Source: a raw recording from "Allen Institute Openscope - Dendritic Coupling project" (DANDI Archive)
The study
Two depths of mouse visual cortex are imaged together to ask whether coupling between apical dendrites and cell bodies of pyramidal neurons depends on how well visual input matches predictions. Mice were habituated to Gabor-patch sequences and natural movies, whose patterns were violated in later sessions.

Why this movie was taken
It is one excerpt of many sessions, not chosen for its content. Awake head-fixed female mouse (Rbp4-Cre;Camk2a-tTA;Ai93, 95 days), anteromedial visual area; two-photon GCaMP6f in layer 5 pyramidal neurons, brighter when calcium rises. Left: nominal depth 18 µm, aimed at apical dendrites. Right: 343 µm, aimed at cell bodies. Planes were simultaneous; bright cells can ghost at the same spot in the other panel. Motion-corrected and denoised by the authors; 9.5 Hz, three raw frames averaged per frame (about 0.32 s), 160 frames, 0 to 50.18 s. Fixed contrast, set separately per panel, gamma 0.7; scale not recorded. Movies: 'worms' forward 0.7–9.7 s; 'Touch of Evil' forward 10.7–19.7 s; 'flower' reversed 20.7–29.7 s; 'flower' forward then reversed 30.7–39.7 s; 'worms' forward then reversed 40.7–49.8 s; about 1 s blank between. Mean running speed 0 cm/s throughout.

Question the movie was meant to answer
How does calcium activity in each plane vary over time, and does it relate to the other plane, movie timing or playback direction?

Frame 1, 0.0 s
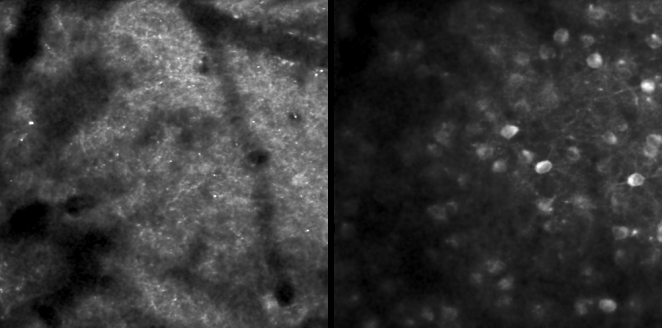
Layer 5 pyramidal neurons collect input at two sites: basal and perisomatic dendrites near the cell body, and an apical tuft just under the pia, where long-range feedback axons typically arrive. Sodium spikes begin near the soma and can back-propagate up the apical trunk. Strong tuft input can trigger dendritic calcium spikes that, in other work, promote somatic bursts. Both raise calcium and so brighten GCaMP6f, and the experiment asks how tightly the two compartments are coupled while the mouse watches familiar or altered movies.

The superficial plane holds a dense felt of fine processes and bright puncta, probably thin tuft branches and spines cut in cross-section, interrupted by unlabelled blood vessels. The deep plane holds scattered cell bodies, several with dim centres because GCaMP6f is largely kept out of the nucleus, and a few thin neurites. Its darker side may reflect shadowing by overlying vessels or weaker expression.

The mouse is stationary and the first movie has not begun, so this is a pre-stimulus state. A handful of somata outshine their neighbours, but one frame cannot separate recent spiking from high indicator expression or resting calcium. Nor can any tuft branch be assigned to a particular soma.

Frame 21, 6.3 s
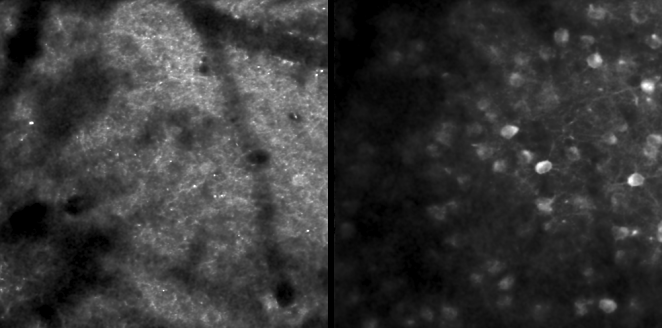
The movie 'worms' has been playing since 0.7 s, yet the layer 5 population gives no obvious collective response. The brightest somata hold nearly constant fluorescence from before onset to 6.3 s, so high indicator content or raised resting calcium explains them better than discrete spike bursts, though steady firing cannot be excluded.

The clearest transient is in one hazy soma, probably partly out of focus, next to a cell with visible dendrite stubs: it rises from 1.6 s, peaks at 1.9 s, about 1.2 s after onset, and is near baseline by 2.5 s. That time course fits a brief spike burst followed by calcium clearance and GCaMP6f decay, but one occurrence cannot tie it to the movie. Smaller rises in two other somata, at 3.8 and 6.0 s, are just as isolated.

The tuft felt shows only scattered flicker of puncta and no matching branch activity, so coupling remains untested here. Soma-sized pale patches in the superficial plane match the positions of bright deep cell bodies and are probably ghosts rather than tuft activity.

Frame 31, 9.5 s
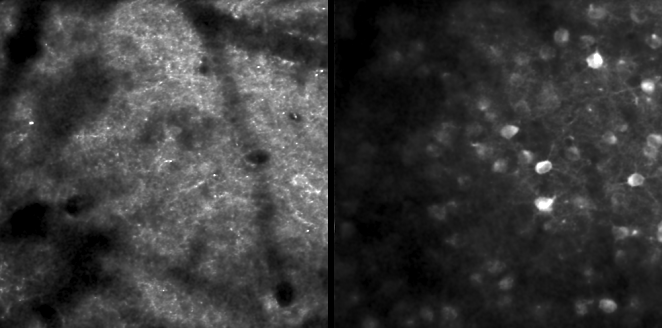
Individual layer 5 neurons now show separate calcium transients, most likely brief spike bursts, while most of their neighbours stay quiet. One of the brightest somata rises further by 8.5 s, peaks near 8.8 s and has fallen most of the way back by 9.5 s. This refines the earlier reading: high baseline fluorescence does not mean that cell is unresponsive. Between 8.8 and 9.5 s, two other somata, one with visible dendrite stubs, jump well above their earlier levels, consistent with recent spiking.

In the superficial plane, several thin, elongated processes stand out at 9.5 s, a shape expected of active tuft branches rather than soma ghosts. They brighten within the same interval as the two somata, which is compatible with back-propagating spikes or shared input, but their parent cells are unknown and a slight focal shift could contribute. The pale soma-sized patch near 8.8 s matches the active deep cell and is probably its ghost.

'Worms' is still playing, so this is not an offset response; a link to its content needs repeats.

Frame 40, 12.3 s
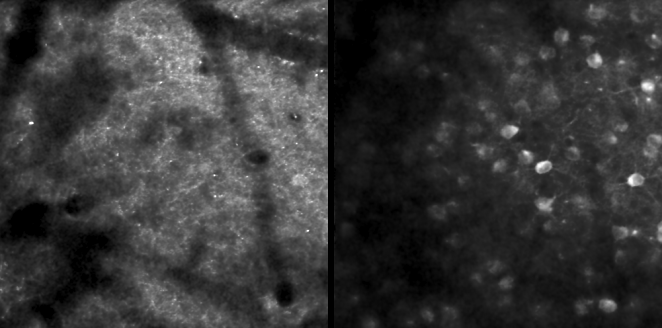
The bursts inferred at 9.5 s have ended: both somata lose most of their extra fluorescence by 10.1 s and are near baseline by 10.4 s. This rapid fall fits calcium extrusion and GCaMP6f's fast decay after firing slows. Although 'worms' stopped at 9.7 s, decay of a brief burst would explain the fall without an offset response. The elongated superficial processes fade over the same interval, strengthening the case for a shared calcium transient, but still not identifying their parent cells.

Other neurons then activate singly. A hazy soma begins to rise at 10.4 s, peaks at 10.7 s and is dim again by 11.4 s; a soma beside the persistently bright oval cell rises at 11.7 s, peaks at 12.0 s and is fading by 12.3 s. The first rise begins just before 'Touch of Evil' appears, so the movie cannot have started it. In the tuft, a small cluster of puncta beside a vessel brightens around 10.4–10.7 s, away from the hazy soma's matching position, so it is probably local dendritic activity rather than that cell's ghost. The population shows no collective onset response.

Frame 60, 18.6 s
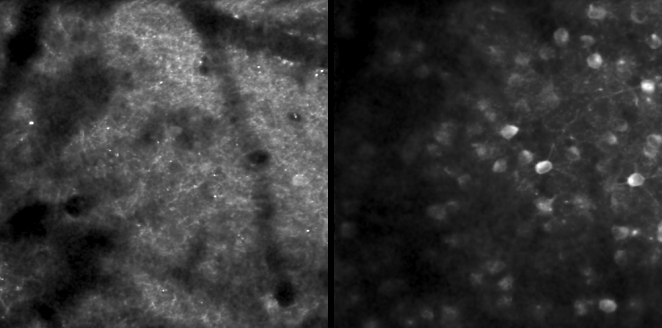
One layer 5 neuron fires what is probably a strong spike burst while most of the population stays near its previous levels. The persistently bright soma with several radiating dendrites is at baseline at 14.5 s, rises at 15.1 s, saturates the display at 15.5 s and is back near baseline by 16.4 s, so its peak size is underestimated. It is a different cell from the oval soma that peaked near 8.8 s, so the two bursts cannot show whether any neuron repeats its timing across movies. Another bright soma near the lower edge has a smaller transient at 14.8 s.

The soma-sized superficial patch brightens and dims with the radiating cell, supporting the ghost reading. Close to it, a faint, straight, beaded process also brightens at 15.1 and 15.5 s and fades with the soma. Its shape and position rule out a ghost of the cell body, so it may be a tuft branch of this neuron weakly invaded by the burst, although one pairing cannot establish that. Elsewhere, thin deep neurites sharpen while a few somata dim slowly, which could be a slight focal shift rather than activity.

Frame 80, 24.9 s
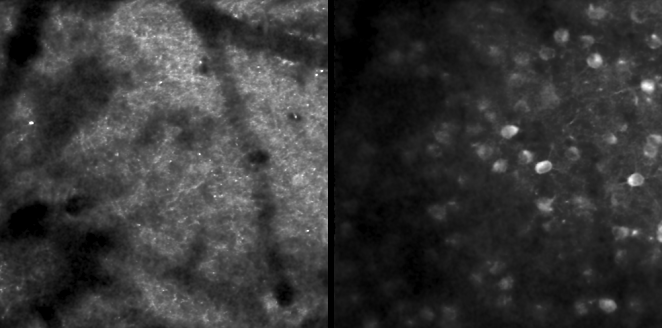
Layer 5 activity remains sparse, with a few neurons giving brief, separate calcium transients, each probably a short spike burst. The soma with dendrite stubs is above baseline at 19.6 s and mostly recovered by 20.8 s. It is probably the stub-bearing cell seen active at 9.5 s. If so, it has fired about 9 s into both 'worms' and 'Touch of Evil', just before each ended. Expectation of the end is possible, but two occurrences could easily be chance.

The largest transient comes in the blank that follows: a soma at the top edge of the field rises at 19.9 s, peaks at 20.2 s and fades by 20.8 s, while the oval soma rises more modestly at 19.9 s. An offset response would look like this, but no comparable soma followed the end of 'worms'. Another soma at the upper side of the labelled group then brightens at 21.8 s, about 1 s after reversed 'flower' began, and a field-edge soma at 22.7 s. Single events cannot show sensitivity to onset or reversal.

The tuft is not wholly silent: a few short branch segments at the margin of the superficial plane brighten at 19.9–20.2 s with the top-edge soma, a possible partner. By 24.9 s both planes are quiet again.

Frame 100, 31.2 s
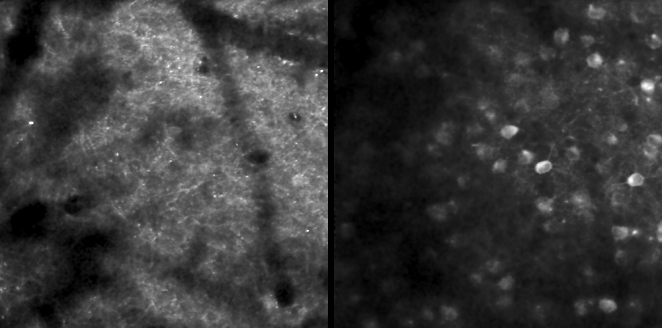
Layer 5 firing stays sparse through the end of reversed 'flower', the blank from 29.7 s and the first half-second of the next 'flower' movie. The brightest somata hold steady fluorescence, so neither the reversed content nor its ending visibly recruits the population. One ring-like soma near the bright oval cell is modestly brighter at 30.3 s and back to its earlier level by 31.2 s. That could be a few spikes followed by calcium clearance, and it falls in the blank, but a single small event does not establish an offset response.

Around 30.3–31.2 s, thread-like tuft branches become slightly clearer while several superficial puncta fade. In the deep plane, some somata dim as fine neurites and a few faint cells emerge. These small mixed gains and losses in both planes fit a slight focal shift better than a tuft-wide calcium event: no branch brightens by more than the felt's ordinary flicker.

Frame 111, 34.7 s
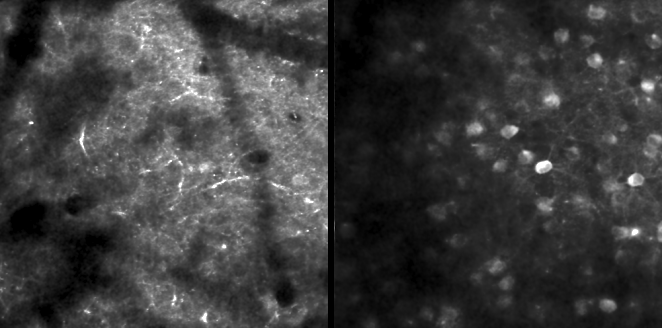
Whole stretches of apical tuft now show convincing calcium transients, probably from dendritic spikes or from back-propagating bursts. Several long branches, spread widely across the superficial plane, begin to brighten at 31.6 s, light strongly together at 31.9 s and are nearly gone by 32.5 s; at 34.7 s a largely different set lights, including a fork with a long arc by a vessel and a distant curved branch. Steady somata and unchanged vessels argue against focal shift. Near-synchronous branches could belong to one tuft or several.

A hazy, spotted soma peaks at 31.6 s and a small lower soma at 31.9 s, so shared activation is plausible, but parentage is untraceable. At 33.1 s the soma with radiating dendrites bursts to saturation, and the straight tuft process beside its ghost lights with it, as at 15.5 s; that repeat makes it a likely branch of this cell. At 33.8–34.1 s the top-edge soma, the oval soma and two neighbours burst. The tuft then shows the oval cell's ghost plus faint branches beside a vessel, far weaker than the sets before and after. The strong branches at 34.7 s appear as the oval soma falls, together with a different hazy soma.

Activity is denser than in the preceding blank, about 1–4 s into 'flower', but one presentation cannot assign it to the movie.

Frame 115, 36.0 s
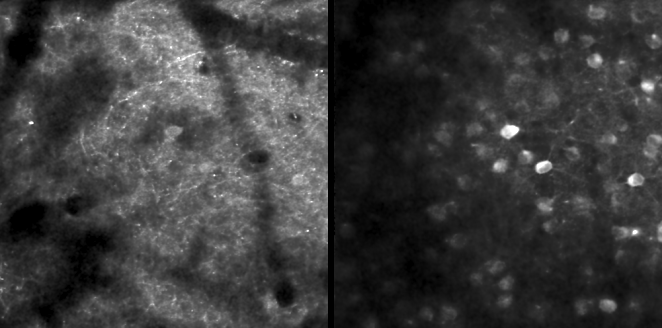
The tuft event ends, and a separate pairing of soma and branches begins. The branches lit at 34.7 s are still visible at 35.0 s and largely gone by 35.3 s, as expected when calcium is cleared after a brief event. Two hazy somata dim over much the same interval; the one that rose and fell most sharply with the branches is the better candidate partner. Several other somata peak at 35.0 s, as the branches are already falling, so they fit less well.

After a quiet spell, an angular soma near the oval cell jumps to saturation at 36.0 s, probably a strong burst, and a dimmer neighbour rises with it. Its ghost appears superficially, but long, arcing tuft branches brighten elsewhere in the same frame and cannot be ghosts of a soma. They could be its back-propagation-driven tuft or another cell's; 0.32 s sampling cannot order them.

If 'flower' reverses at its midpoint, about 35.2 s, the lull shows no immediate collective response, and the later burst is only one coincidence.

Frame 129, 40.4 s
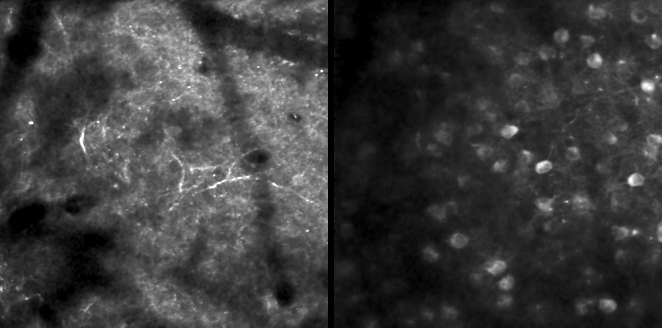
Branch calcium rises and falls with the angular soma, then a new tuft event begins with no movie on screen. At 36.3 s the arcing branches reach their peak in the same frame as the angular soma; both are falling at 36.6 s. The soma itself stays saturated then, but its unsaturated ghost has lost nearly half its extra signal. Soma and branches thus share one time course, with thin dendrites clearing faster, which suits a burst invading the cell's own tuft.

Other somata couple less visibly. The stub-bearing soma and a ring-like lower soma peak at 37.9 s with only short branch segments, and the hazy, spotted soma bursts at 39.4 s. The small lower soma peaks at 40.1 s, about as strongly as at 31.9 s, yet the long branches lit then stay dark. Either they belong to another cell or its invasion of the tuft fails this time.

At 40.4 s, about 0.7 s after 'flower' ended, the fork and arc near a vessel and the distant curved branch light along much of their length. They overlap the branches lit at 34.7 s. The small lower soma is already dimming, whereas a larger lower soma starts to rise in this frame and is the better partner. An offset response is possible, but earlier endings brought no comparable tuft event.

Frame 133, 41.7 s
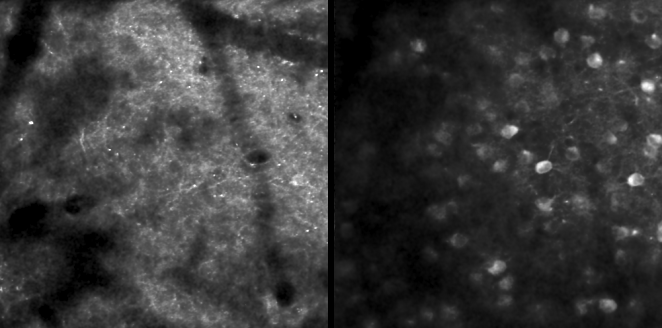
The apical tuft event peaks at 40.7 s, when additional fine branches join, then collapses. The fork and arc lose most of their signal by 41.0 s, while the curved branch fades more slowly. Thin dendrites clear calcium quickly, so the difference could reflect branch calibre, calcium load or separate parent cells.

The larger lower soma, with short dendrite stubs, follows these branches closely. It was already rising at 40.4 s, when they first lit, and saturates at 40.7 s as they peak. It stays bright at 41.0 s while they clear, as expected of a soma with more calcium to remove per unit of membrane. This makes it the leading candidate parent, and 0.32 s sampling cannot say which compartment led. The ring-like lower soma and two smaller neighbours also peak at 40.7 s, so a shared drive to several cells remains plausible; the small lower soma that peaked at 40.1 s does not fit.

The tuft event began before 'worms' started at 40.7 s, so movie onset did not trigger it. A soma at the field edge then peaks around 41.0 s, and another on the sparsely labelled side appears at 41.7 s, neither with obvious tuft branches.

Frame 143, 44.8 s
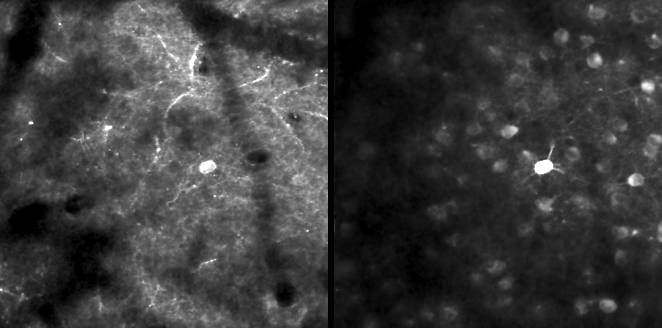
Layer 5 and its tuft go quiet for about two seconds, then produce the clearest pairing of soma and tuft so far. The soma on the sparsely labelled side fades by 42.3 s, and the large lower soma recovers over the next second or so. At 44.5 s the oval soma is saturated and bright branches appear widely across the superficial plane; both strengthen at 44.8 s, when its proximal dendrites stand out, consistent with a strong spike burst carrying calcium into the dendrites. None of this was present at 44.2 s.

The soma-sized superficial patch is the cell's ghost, but the long branches are not. No other soma visibly jumps. The branches also retrace those that lit faintly beside the vessel during this cell's burst at 34.1 s, when the other active somata were ones now silent. The oval neuron is therefore a strong candidate parent, though cells outside the field could contribute.

The two bursts differ in size. The soma saturates both times, but its ghost is about twice as bright now, and the branches over four times as bright. Calcium in the tuft may thus grow more steeply than in the soma, as back-propagating bursts or dendritic spikes would allow; in other V1 layer 5 neurons, small somatic events attenuate on the way to the tuft [PMC6974354].

If 'worms' reverses near 45.2 s, this event precedes the reversal and was not triggered by it.

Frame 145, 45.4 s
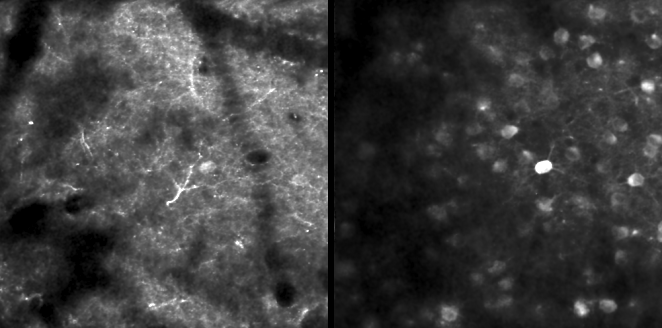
The oval cell's tuft event collapses and a largely different set of branches takes over. Most long branches lit at 44.8 s are much fainter by 45.1 s. The oval soma still saturates the display, but its ghost, which does not, has already dimmed by about 40% and falls further by 45.4 s. Soma and branches are therefore clearing calcium together, the thin branches faster, as expected if they belong to one cell.

At 45.4 s a forked dendrite beside the ghost lights strongly, with shorter branches elsewhere. Its lower segment was faintly visible before, so a process with modest calcium now receives a much larger load, probably from a dendritic spike or back-propagating burst. The oval soma does not rise again, so the parent is probably another cell: one soma at the lower edge rises from 45.1 s, a second lower-edge soma begins to rise at 45.4 s, and others brighten in the same frame.

If 'worms' reversed near 45.2 s, this follows closely, but similar branch turnover occurred without a reversal, and one soma was already rising.

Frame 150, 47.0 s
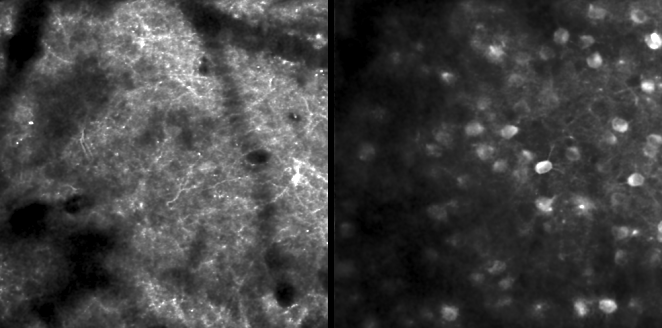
The second tuft event grows before it ends: by 45.8 s the forked dendrite is joined by a branch far to one side and long segments around and beyond a vessel. This spread suggests recruitment of more branches or of several tufts. The lower-edge soma that began rising at 45.4 s saturates in the same frame, while the one that rose first is already fading and fits less well. A soma near the top, a field-edge soma and a hazy streaked structure peak at 45.8 s too, however, so shared drive is equally plausible. The branches mostly clear by 46.4 s, while the oval soma recovers slowly. Some segments near the vessel lie where branches lit at 9.5 s, so this part of the tuft is probably being reused.

The stub-bearing soma peaks at 46.4 s and another hazy cell at 46.4–46.7 s, with no strong new branches. At 47.0 s a superficial knot lights with branches radiating from it, probably an apical branch point. The steady radiating soma at the matching position argues against a ghost. Several other somata rise at once; a field-edge soma that saturates and a weaker one beyond it match the knot best.

Activity is dense after the presumed reversal, but it began beforehand, and 'flower' showed a lull there.

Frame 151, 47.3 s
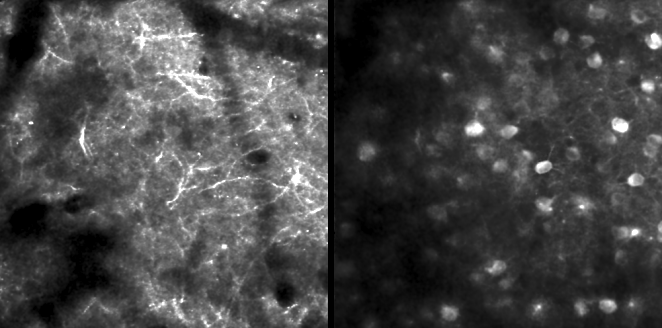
The apical tuft now produces its most widespread calcium event so far in this excerpt. Between 47.0 and 47.3 s, branches that were faint or only modestly bright light strongly together: a fork near a small vessel, a transverse branch higher up, the arc, the distant curved branch and the fork beside the oval cell's ghost. Vessels and many somata are unchanged, so focal shift is unlikely. Several of these are returning. The fork beside the ghost was lit at 45.8 s, whereas the arc and most of the distant curved branch retrace those lit at 34.7 and 40.7 s; a closely neighbouring branch was lit at 45.8 s. Different tufts, each active before, are thus firing at nearly the same time.

The knot stays almost as bright as at 47.0 s while these sets join it. Several separated somata rise in this frame, two to saturation, and others dim. The large lower soma and the lower-edge soma both begin to rise, as they did with the arc at 40.4 s and the fork at 45.4 s. The event therefore probably involves several neurons, with back-propagating bursts, dendritic spikes or both; 0.32 s sampling cannot order them. The oval soma shows no new rise, weakening its claim to the adjacent fork.

The event comes about 2 s after the presumed reversal, too late and unrepeated to assign to it.

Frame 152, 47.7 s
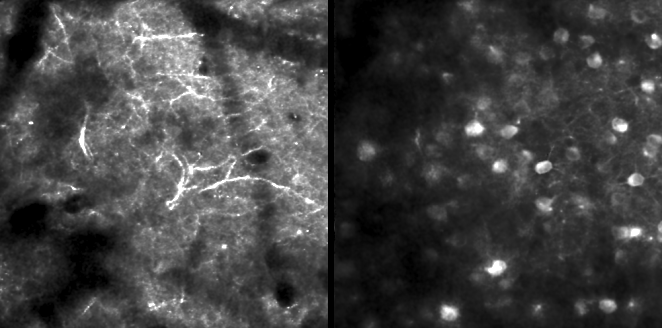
Activity in the apical tuft separates into two time courses, pointing to at least two dendritic sources. The knot and most of its fine radiating branches collapse towards background by 47.7 s, while the fork beside the oval cell's ghost, a linking branch near the vessel and the long arc load with still more calcium. The arc runs past the fading knot, so these are probably overlapping dendrites of different neurons. The somata that rose with the knot fall with it.

The large lower soma jumps to saturation and the lower-edge soma brightens strongly in the same frame. Each repeats an earlier pairing: the large lower soma saturated at 40.7 s with the arc and link, and the lower-edge soma at 45.8 s with the fork beside the ghost. The brightest branches now look like those two earlier patterns combined, so two tufts, one for each soma, explain the frame better than one parent. Tracing is still needed, since other somata also rise. In other V1 layer 5 neurons, nearly every tuft event has a somatic partner [PMC6974354], which fits these matched pairs.

Bursts invading the tufts or dendritic spikes could sustain the rise; 'worms' continues, with no new transition to explain it.

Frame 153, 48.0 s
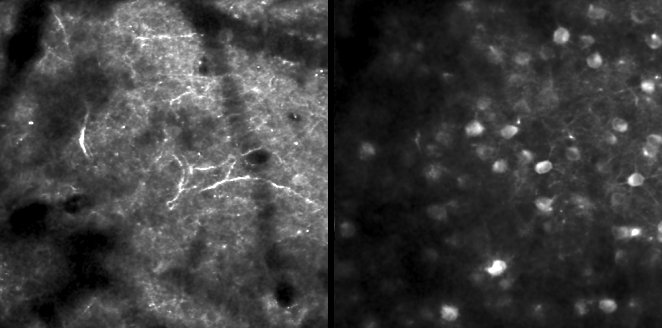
The tuft event is now ending. The fork beside the oval cell's ghost, the arc and the upper transverse branch all lose signal by 48.0 s, as expected if the dendritic drive has stopped and calcium is being cleared. The fork's own branches fall furthest, while the arc and the distant curved branch keep most of theirs; wider dendrites, a larger initial load or later firing in the parent cell would all do this.

The lower-edge soma dims with the fork, while the large lower soma stays saturated as the arc stays bright. That fits the repeated pairings of the lower-edge cell with the fork and the large lower cell with the arc, although saturation hides any early decline and somata clear calcium slowly. Several other somata dim too, including one that was strongly bright among the densely labelled group.

One soma at the upper side of that group rises, with a weaker hazy neighbour, and a few fine branches beneath its superficial position begin to brighten against the general decline. Two small deep spots also brighten, possibly dendrites in cross-section. 'Worms' is still playing, so the decline is not an offset response.

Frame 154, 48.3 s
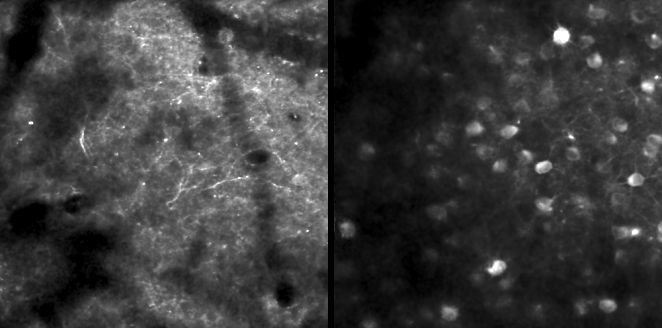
The widespread tuft drive has stopped, and calcium is clearing from nearly every branch lit at 47.7 s. The link near the vessel and the upper transverse branch fade almost into the felt, while the fork's lower stem, the arc's middle stretch and the distant curved branch remain dimly visible. This uneven decline fits faster clearance in thinner segments or smaller initial loads. The large lower soma has also begun to dim, following the arc with the lag expected of a cell body.

Meanwhile, the upper soma that was rising at 48.0 s jumps to saturation, with short proximal dendrites now visible, probably a strong spike burst. Its ring-shaped superficial counterpart lies over a dark vessel, strongly supporting a ghost. A separate group of fine branches just beneath the ghost, and a thin process beyond the next vessel, brighten in the same frame while everything around them fades. They were dark at 47.7 s and rose with the soma at 48.0 s, so they are probably its tuft, invaded by the burst but more modestly than the long branches seen earlier. A soma at the sparse side's edge also brightens, apparently independently.

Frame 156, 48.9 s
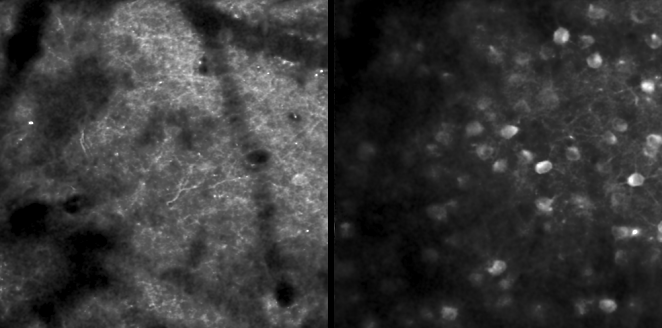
The layer 5 network is quieting in both planes, with calcium falling and no convincing new burst. The upper soma drops sharply by 48.6 s and further by 48.9 s, so its firing was probably brief. Its superficial counterpart over the vessel fades in step, confirming that it is a ghost. The fine branches that lit beneath it at 48.3 s lose about three-quarters of their signal by 48.6 s, faster than the soma, as thin dendrites with much membrane per volume should. No further branches follow, so the tuft response was not delayed.

The large lower soma also leaves saturation, and the sparse-side edge soma is almost gone. In the tuft, the upper transverse branch and the distant curved branch sink towards background, while the fork and the arc's middle stretch remain faintly traceable at 48.9 s, over a second after their strong signal. Residual calcium is likely, though some low-level activity or a higher indicator content could keep them visible; the fork's stem was already faintly visible before 45.4 s.

'Worms' plays until about 49.8 s, so this quieting precedes its end and is not an offset response.

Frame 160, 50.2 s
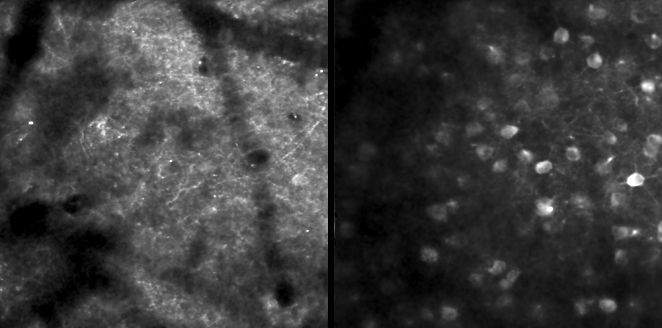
Layer 5 and its tuft stay quiet until about 49.5 s, then activity restarts as 'worms' ends. A ring-like soma near the oval cell rises modestly by 49.5–49.9 s. At 49.9 s, a superficial knot near the distant curved branch begins to light, then strengthens by 50.2 s. No bright soma lies at its matching position, so it is probably dendritic rather than a ghost.

At 50.2 s the soma with radiating dendrites jumps to saturation, the stub-bearing soma brightens strongly on one side, and several dim sparse-side somata and an elongated deep process appear. The long, straight tuft branch near the radiating cell's ghost lights again. It also lit during that cell's two earlier strong bursts, at 15.5 and 33.1 s. Other somata are active now, but none shares all three occasions, so this branch is probably part of the radiating neuron's tuft, repeatedly invaded by its bursts.

The knot starts too close to the 49.8 s ending to assign to it. The radiating cell's burst, like the 40.4 s tuft event, could be an offset response, but its earlier bursts came in mid-movie, earlier endings brought little or no tuft activity, and late activity is frequent anyway. The recording ends before decay can be seen.

